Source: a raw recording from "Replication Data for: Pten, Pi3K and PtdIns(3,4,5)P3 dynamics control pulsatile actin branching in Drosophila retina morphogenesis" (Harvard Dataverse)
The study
The authors film living Drosophila retinas (pupal, inferred; exact age not recorded) by confocal microscopy, mostly for about an hour, comparing wild-type eyes with eyes altered in Pten, Pi3K or Rac, using reporters of junctions, actin, myosin II and PIP3 signalling. Pi3K makes the membrane lipid PIP3; Pten removes it.

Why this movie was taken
It is one of several recordings of mosaic eyes with Act-FLP-out GAL4 clones expressing a constitutively active Pi3K catalytic subunit (Pi3K-CAAX). Green is tGPH, a GFP-tagged PH domain that senses PIP3; magenta is UAS-RFP, marking the clones (inferred from the genotype); overlap is white. The view is face-on: in general, each ommatidium has four cone cells inside two primary pigment cells, surrounded by lattice cells and bristles. There are 81 frames about 60 s apart, 0 to 80 min, at 0.133 µm per pixel; no stimulus is recorded. Each frame is a maximum projection of 10 planes 0.4 µm apart, z-aligned, smoothed and downscaled, with fixed contrast per channel. The eye is curved and the slab thin, so dark edges, changing visible area or fading may reflect focus drift or bleaching; whole-field jumps are probably movement.

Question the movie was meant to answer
How is the PIP3 sensor distributed in a retina with Pi3K-CAAX clones, and does it change over time?

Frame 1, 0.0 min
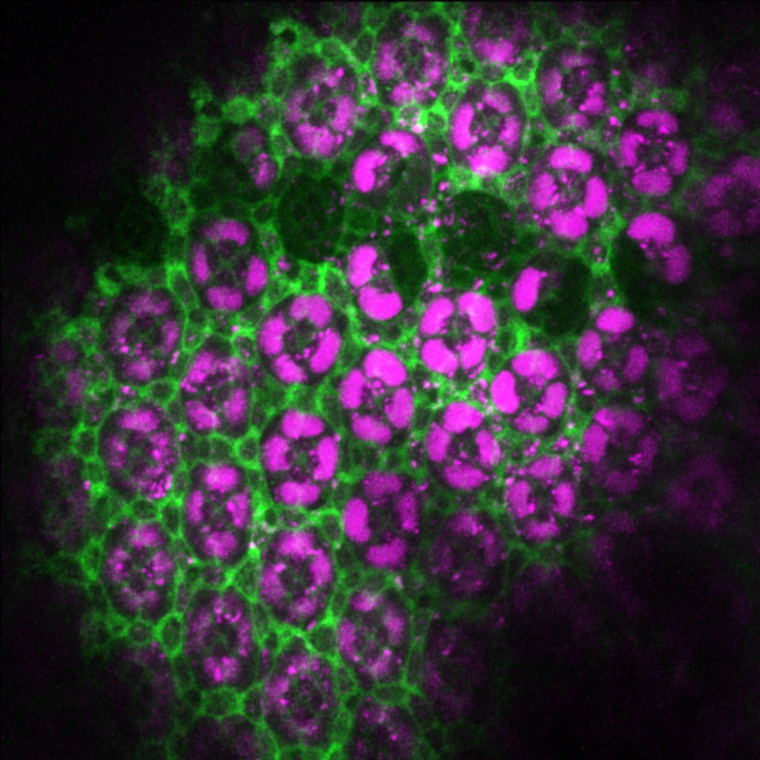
This pupal retina is an epithelium of repeating ommatidia, where four cone cells sit within two primary pigment cells and a lattice of narrow pigment cells and bristle groups joins neighbouring units. Normally Pi3K makes PIP3 at the plasma membrane and Pten removes it, and in many cells this balance influences actin and contractility at cell contacts. Here the CAAX tail anchors the Pi3K catalytic subunit to the membrane, so clone cells should make PIP3 continuously. tGPH reports this by moving from cytosol to membrane, while RFP marks the likely expressing cells.

Most of the visible tissue appears to belong to clones: RFP fills four cone-cell profiles, probably cell bodies or nuclei, in most ommatidia. A band escaped, with some ommatidia lacking RFP and others having only one or two labelled cone cells, so clone boundaries run through single ommatidia. tGPH outlines lattice cells throughout and is on average about a fifth brighter around RFP-rich ommatidia than around the RFP-free ones, which would fit locally raised PIP3. Ommatidial interiors, by contrast, are about equally dim with or without RFP, so the difference, if real, lies in the lattice. Lattice cells carry mainly RFP puncta, possibly vesicles, so their genotype is hard to assign. Depth differences across the curved eye could also contribute, and one frame cannot show whether PIP3 is steady or fluctuating.

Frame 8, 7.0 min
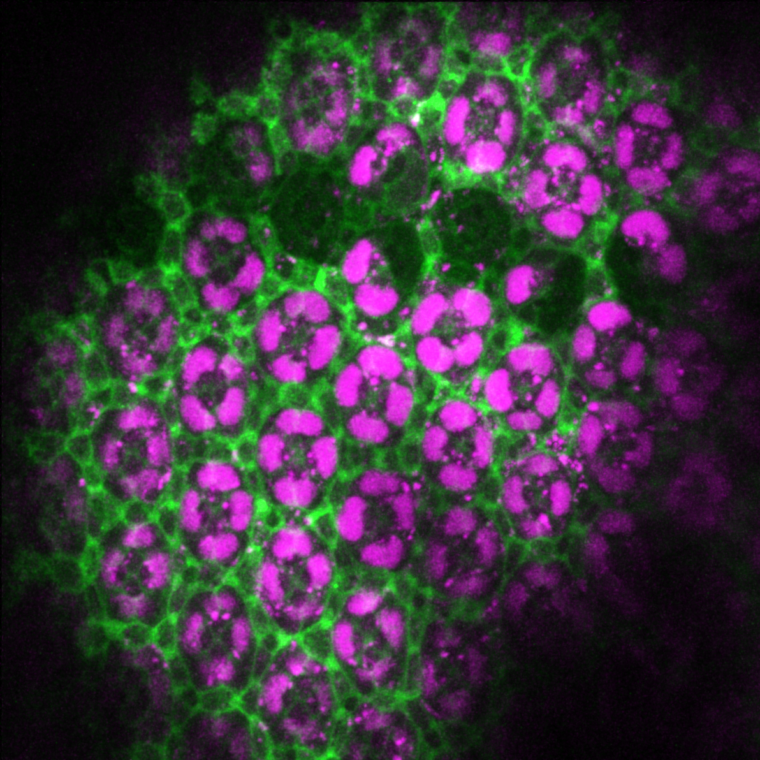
The clone cells hold their PIP3 pattern steady over these seven minutes. Lattice cells around RFP-rich ommatidia stay outlined by tGPH, including a bright patch at the edge of the RFP-poor band. That persistence fits a membrane-tethered Pi3K supplying PIP3 continuously, probably balanced by Pten, rather than large pulses across the tissue; smaller changes at single contacts could still be hidden by the projection.

Ommatidia keep their arrangement and their mosaic makeup. The cone-cell profiles become fuller in several ommatidia, most clearly at the lower end of the visible tissue, probably because the slab now samples a slightly deeper level of the cells, so this is not evidence of rising RFP expression. Overall tGPH climbs by about 7% alongside a similar rise in RFP, which a depth change explains better than new PIP3.

The RFP puncta are the most mobile component: they regroup from minute to minute among lattice cells and inside ommatidia. This is probably vesicle traffic, although the sampling is too coarse to follow individual puncta. Where they overlap tGPH, projection alone could bring the signals together.

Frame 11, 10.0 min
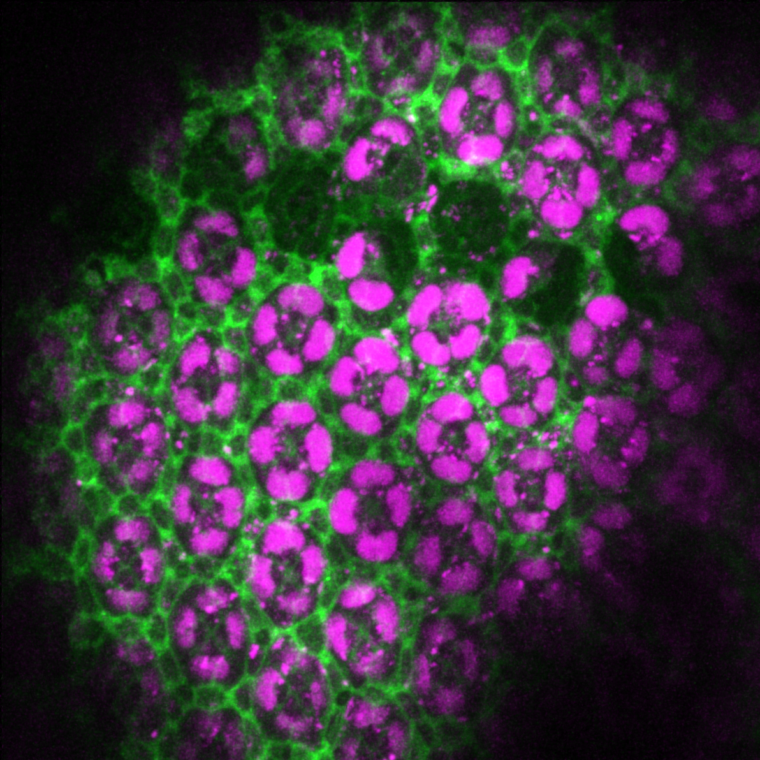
The retina keeps its PIP3 pattern without any tissue-wide rise, fall or wave, as expected if tethered Pi3K supplies the lipid continuously and its removal keeps pace. Lattice cells remain outlined by tGPH, and the brightest patch bordering the RFP-poor band persists through all three minutes. The tissue shifts as a unit by about 1 µm, so this is probably movement rather than cell rearrangement.

Several lattice contacts inside the band also carry clear tGPH, so the band is not simply PIP3-poor tissue; some of its lattice cells may belong to the clone, which RFP cannot settle here because it fills cone cells but not lattice cells. RFP-filled ommatidia have little tGPH around their cone-cell profiles, so cell type and depth matter as well as genotype. The RFP-free ommatidium toward the left of the band now shows faint tGPH outlines, possibly from a small focus change.

RFP puncta continue to regroup. The patch where RFP and tGPH overlapped, below the band, breaks up into smaller spots, more consistent with moving vesicles than with a stable PIP3-rich contact.

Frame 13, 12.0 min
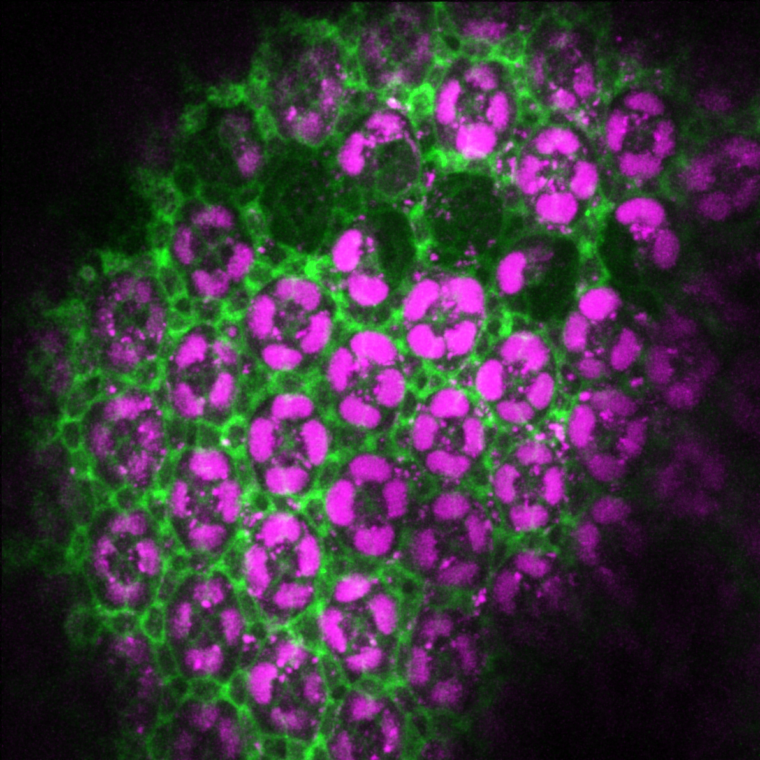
The retina still keeps its PIP3 pattern, now down to single lattice sites. At the upper border of the RFP-poor band, just below a fully labelled ommatidium, the broad tGPH patch shows a darker gap between its parts at 11 min, but its brightness does not fall through 12 min. The gap probably outlines the interior of a lattice cell rather than a loss of PIP3. The bright patch at the lower left border of the band also persists. Stable hot spots are what a continuous membrane-bound Pi3K should give. In a wild-type eye recorded in the same study, by contrast, bright tGPH contacts appear and fade within minutes.

A thin RFP arc appears at 11 min along one flank of a labelled ommatidium below the band and is fainter at 12 min. It probably follows the edge of a primary pigment cell that carries RFP and comes briefly into the slab, rather than new expression. RFP puncta continue to regroup.

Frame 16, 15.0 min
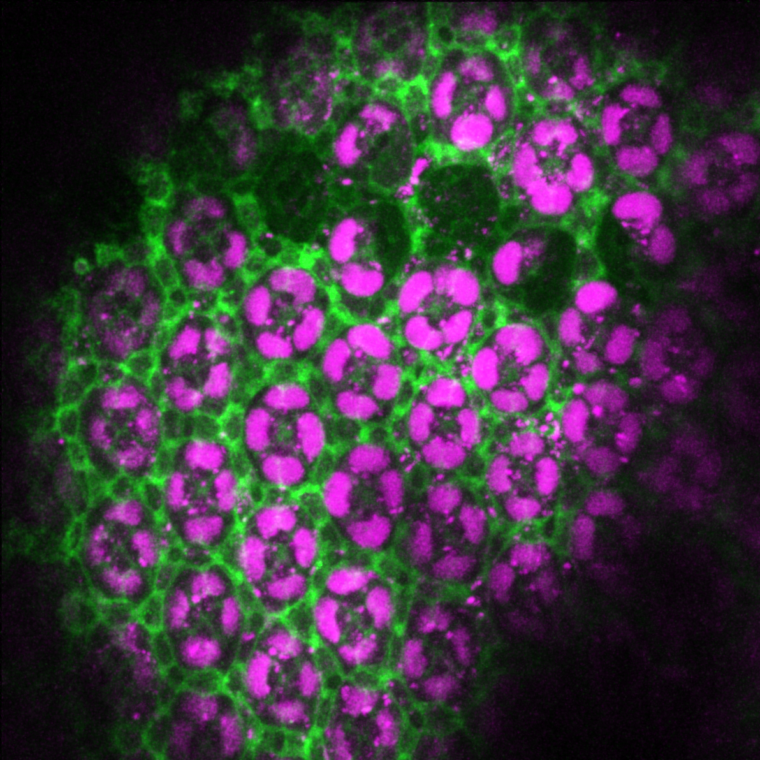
The lattice keeps its PIP3 pattern, and the sites that can be followed do not pulse. At the upper border of the RFP-poor band, the broad tGPH patch beneath the fully labelled ommatidium is as bright at 15 min as before, or slightly brighter, and keeps its extent. Where three labelled ommatidia meet below the band, lattice contacts form a tGPH crossing that looks a little tighter at 14 min and looser at 15 min, but its brightness changes by no more than ordinary frame-to-frame variation. Small apical shape changes or a slight focus shift could loosen and tighten it without any change in PIP3.

RFP puncta remain the moving part of the scene. Beside the RFP-free ommatidium, puncta that are scattered at 13 to 14 min form an elongated cluster by 15 min, probably gathered vesicles. Cone-cell labelling and ommatidial arrangement are unchanged.

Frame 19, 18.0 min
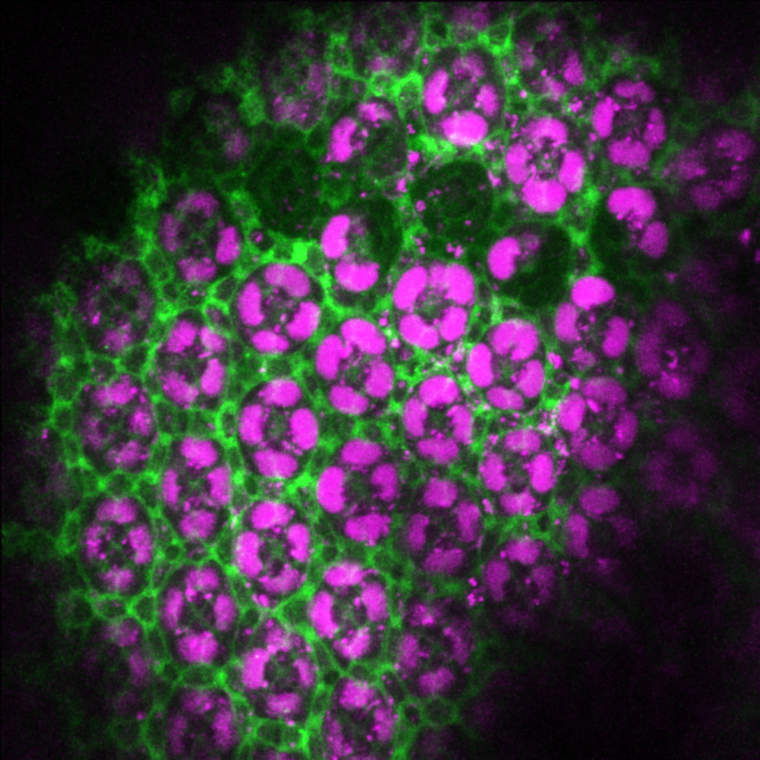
The clone-rich tissue still holds its PIP3 pattern, and the compact tGPH patch at the lower left border of the RFP-poor band persists. Local change is mainly in cell shape. Left of centre, a lattice cell flanking a fully labelled ommatidium is already ringed by tGPH at 15 min and stays ringed to 18 min; its profile becomes narrower and more upright while the ring keeps nearly the same brightness. This cell therefore seems to adjust its apex without gaining PIP3, although a slight depth shift could also alter its outline. The broad patch at the upper border of the band strengthens by only about a tenth.

Where the three labelled ommatidia meet below the band, tGPH is mixed with RFP puncta at 18 min, and its small changes are too close to ordinary flicker to call a pulse.

The elongated RFP cluster beside the RFP-free ommatidium is a chain of spots at 16 min and has broken apart by 17 to 18 min, supporting a transient vesicle group over a fixed structure. Cone-cell labelling and neighbour arrangement remain unchanged.

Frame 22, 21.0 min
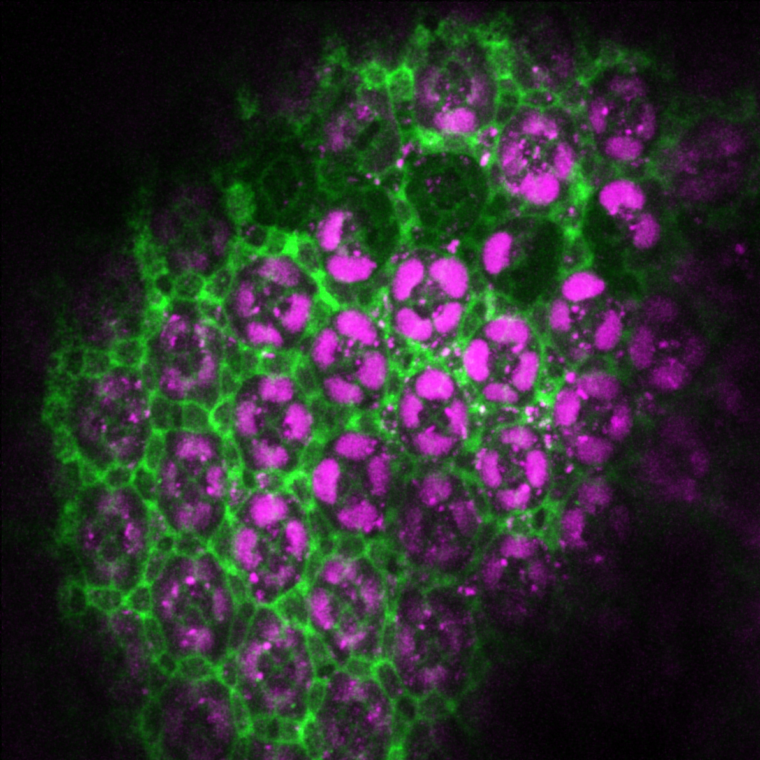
The retina is suddenly sampled at a more apical level, rather than changing its PIP3 signalling. From 18 to 20 min the pattern is nearly steady. Between 20 and 21 min RFP drops by about a quarter across the field and tGPH by about a tenth, in one step: cone-cell profiles shrink or give way to puncta, with ommatidia near the margins losing roughly a third or more and central ones about a tenth. This is far too fast and widespread for RFP loss. A refocus or a jerk of the whole eye is more likely than slow flexing of the epithelium.

Lattice cells meanwhile gain thin, closed tGPH outlines on the left and lower sides, and fine tGPH seams between cone cells become clearer inside labelled ommatidia. This suggests that RFP fills cone-cell bodies or nuclei below the surface, while tGPH is most sharply resolved at narrow apical ends.

The RFP-free ommatidium in the band remains ringed by tGPH, and the compact patch at the band's lower left border persists, so the main pattern survives the step. Because depth alone can sharpen outlines this much, sharpening by itself is weak evidence for PIP3 gain.

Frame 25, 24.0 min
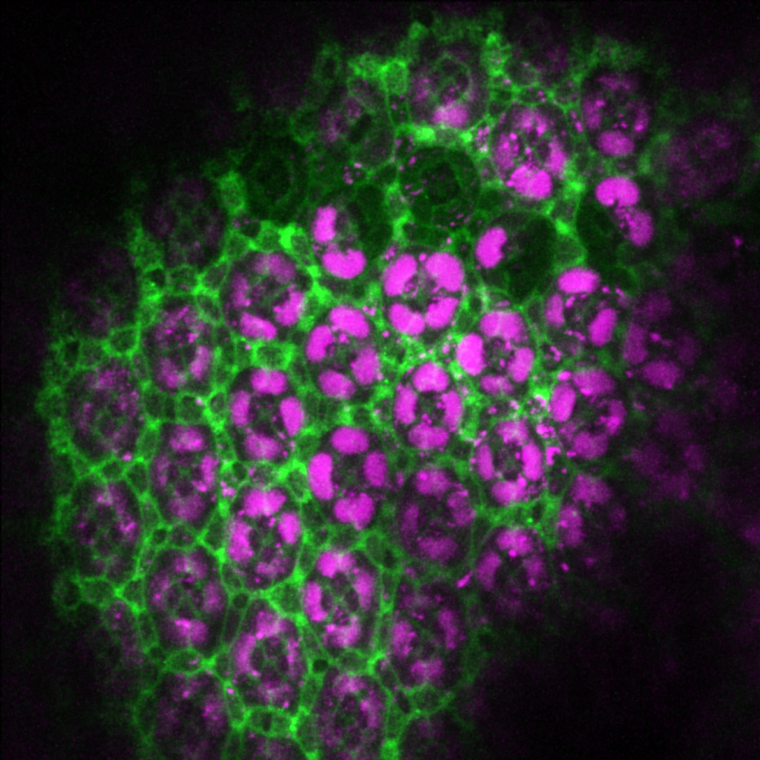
Lattice cells seem to be reshaping contacts one by one while the tissue's overall PIP3 pattern holds. Along the lower left border of the RFP-poor band, a long tGPH-rich contact between a fully labelled ommatidium and its mosaic neighbour shortens into a compact patch by 23 to 24 min. Just below that fully labelled ommatidium, a lattice cell already outlined by tGPH at 21 min becomes more sharply ringed by 23 min and about 15% brighter by 24 min. Lattice contacts in other pupal eyes shorten and lengthen through actomyosin pulses, so contraction at one contact and apical widening at the other are plausible. tGPH alone cannot separate this from local PIP3 change, and depth still matters.

The new level tilts rather than returning to the old one: some lower ommatidia regain slightly fuller cone-cell profiles by 24 min, while those toward the upper margin keep fading. RFP seen again in the lower ones was never lost. Ommatidia keep their neighbours, and RFP puncta continue to regroup.

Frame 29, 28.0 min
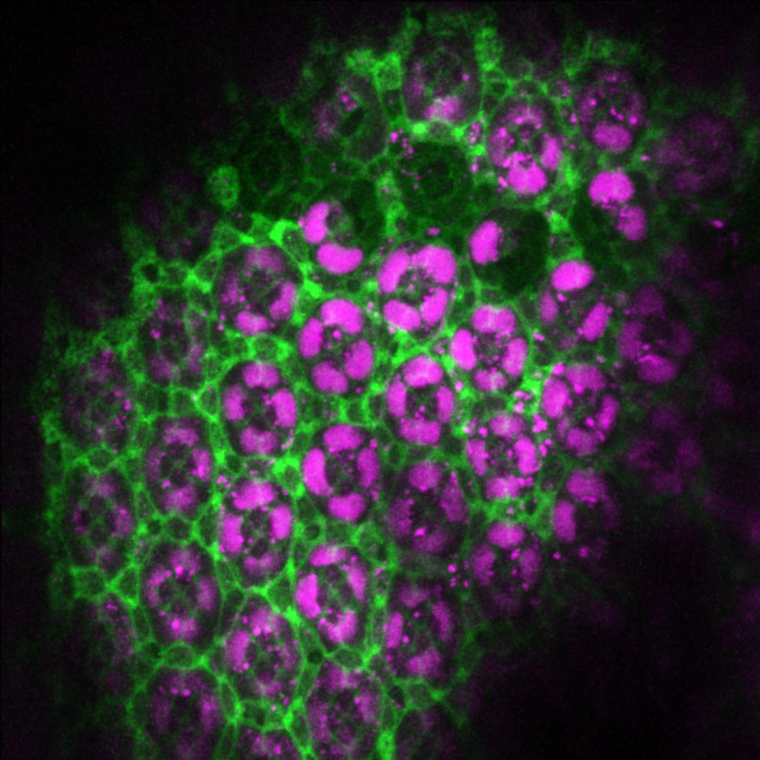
Lattice cells keep remodelling individual contacts while the overall PIP3 pattern holds. At the upper border of the RFP-poor band, the broad tGPH patch draws into a compact, bright spot on one side of an outlined lattice cell, with a second spot brightening on its other side by 28 min. The first spot covers less area than at 24 min but keeps its peak brightness, as expected if membranes crowd together or the cells narrow apically; local PIP3 turnover remains possible. At the lower left border of the band, dense tGPH persists as a cap over a clearly outlined, elongated lattice cell. Lower down, between three labelled ommatidia, a bright patch and an open tGPH ring sit side by side throughout, so contacts can also stay stable.

To the right, where RFP puncta and tGPH overlapped through 26 min, the puncta scatter at 27 to 28 min while tGPH remains. The overlap was therefore probably transient vesicle crowding over a PIP3-bearing contact. Beside the RFP-free ommatidium, puncta merge into an elongated cluster at 26 to 27 min and separate by 28 min. Ommatidia keep their neighbours and mosaic labelling.

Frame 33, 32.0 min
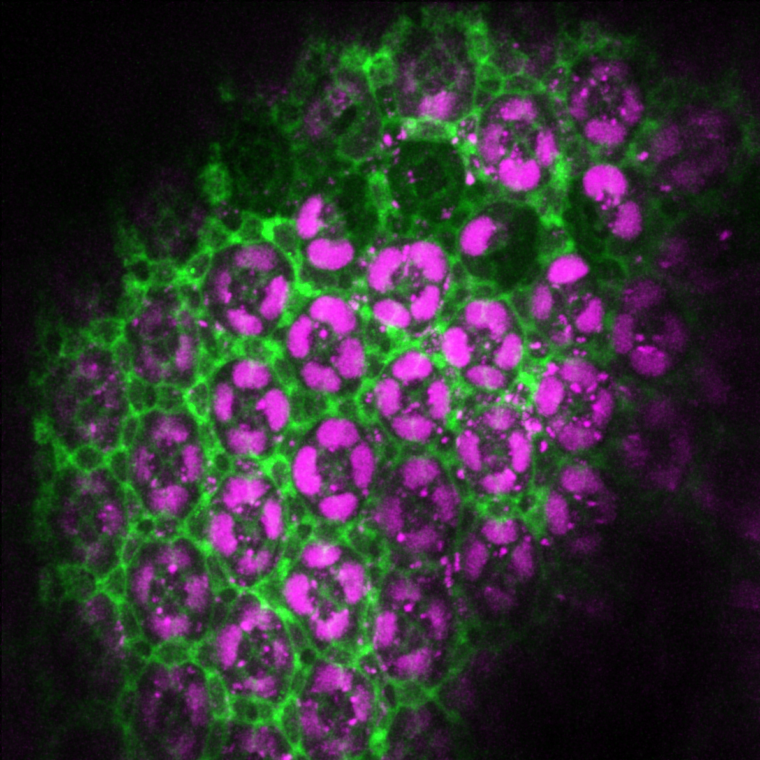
One lattice site now loses its dense tGPH while the rest of the clone-rich pattern holds. At the upper border of the RFP-poor band, two bright spots flank an outlined lattice cell at 28 min; the left one fades from 30 min and is a weak ring by 32 min, while the right one stays nearly as bright. Cone-cell labelling in the ommatidium just above is unchanged, and the two spots lie only a few micrometres apart, so a focus shift does not easily explain a one-sided loss. The cell may be losing PIP3 at that contact, or its membranes may be spreading as the apex relaxes.

The compact patch at the band's lower left border persists, so instability is not shared by all bright sites. A thin RFP arc on the flank of a labelled ommatidium below the band, present at 28 min, has broken into puncta by 29 min and faded by 30 min, probably vesicles or a thin sheet of labelled cytoplasm along a pigment-cell edge. Neighbour relations are unchanged, and the tissue drifts together.

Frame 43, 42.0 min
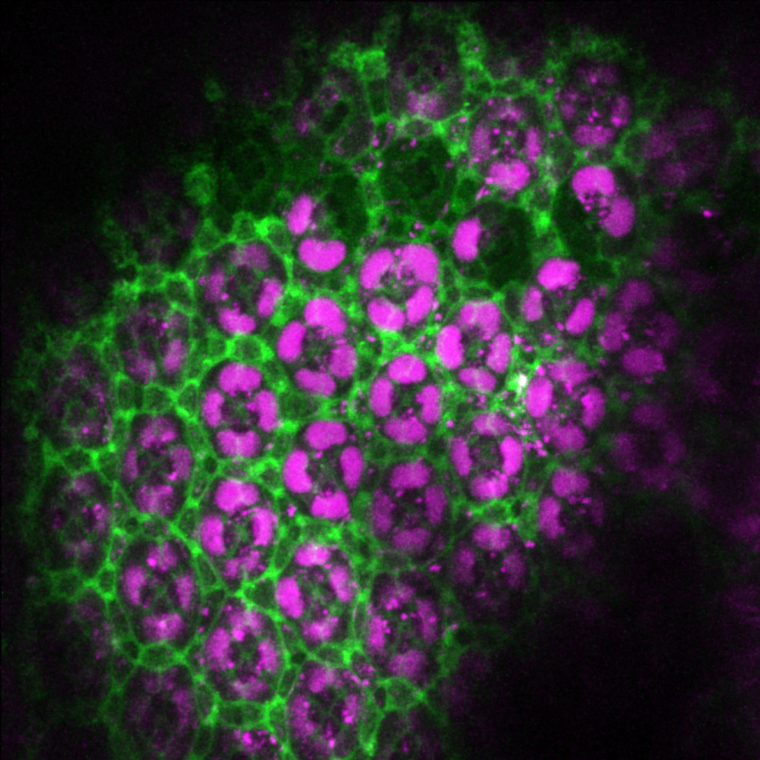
The lattice cells redistribute dense tGPH between contacts under a steady overall PIP3 supply. Left of centre, a short contact between labelled ommatidia goes from faint to a compact bright bar by 40 min and stays bright at 42 min, although cone-cell labelling on either side barely changes; local PIP3 gain or membrane crowding could do this. At the upper border of the RFP-poor band, the left spot goes on fading while its right-hand partner stays bright, although that ommatidium is also sinking out of the slab. Where three labelled ommatidia meet below the band, tGPH stays strong as a crossing beside an outlined, triangular lattice cell, without clear pulses. The patch at the band's lower left border also stays compact.

Further right, RFP and tGPH overlap brightly at 35 min, the RFP forms a loose cluster or ring through 40 min, and a compact overlapping spot returns at 42 min. Vesicles therefore seem to gather here repeatedly, possibly in one lattice or bristle cell; projection still prevents proof of a shared membrane. Cone-cell labelling and neighbour relations hold.

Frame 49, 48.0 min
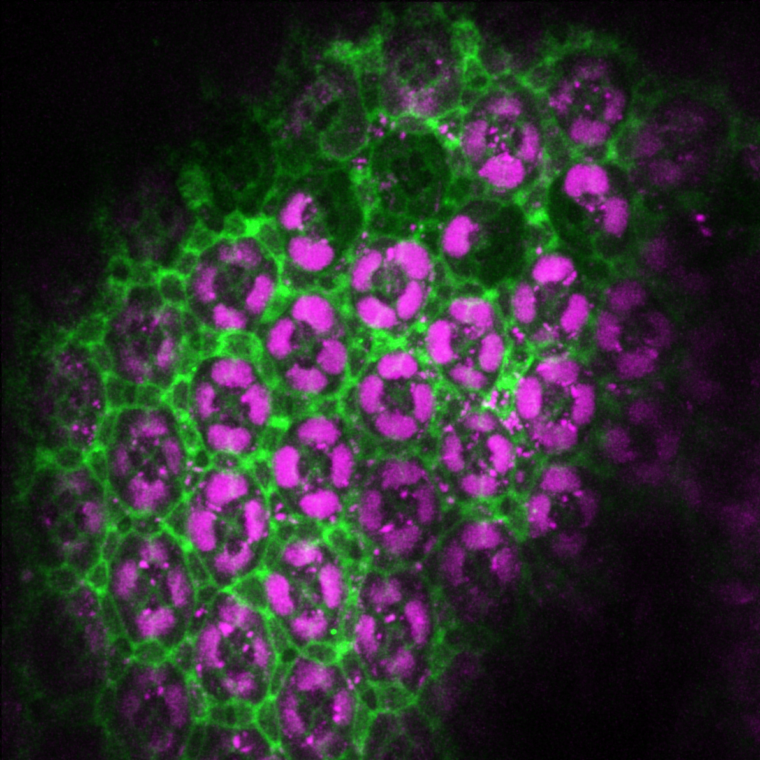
The lattice cells keep the overall PIP3 pattern while membrane and vesicles at one site come apart. Between labelled ommatidia right of centre, the compact RFP and tGPH overlap lasts from 42 to 46 min. By 47 min the RFP lies mostly below a tGPH patch, and by 48 min it is scattered puncta while tGPH forms a broad, elongated patch. The vesicles therefore probably gather beside a PIP3-bearing contact rather than forming part of it, and the contact does not need them to stay tGPH-rich.

Left of centre, a lattice cell keeps a strong tGPH outline that encloses a larger apex by 48 min, with little change in brightness, so the cell probably widens without gaining PIP3. The compact bar just below it stays strong throughout. Cone-cell profiles nearby stay similarly full, which argues against a large depth shift.

A thin RFP arc follows the flank of a lower-right ommatidium at 43 min and is replaced by separate puncta at 44 min, again probably a pigment-cell edge or passing vesicles. Neighbour relations hold.

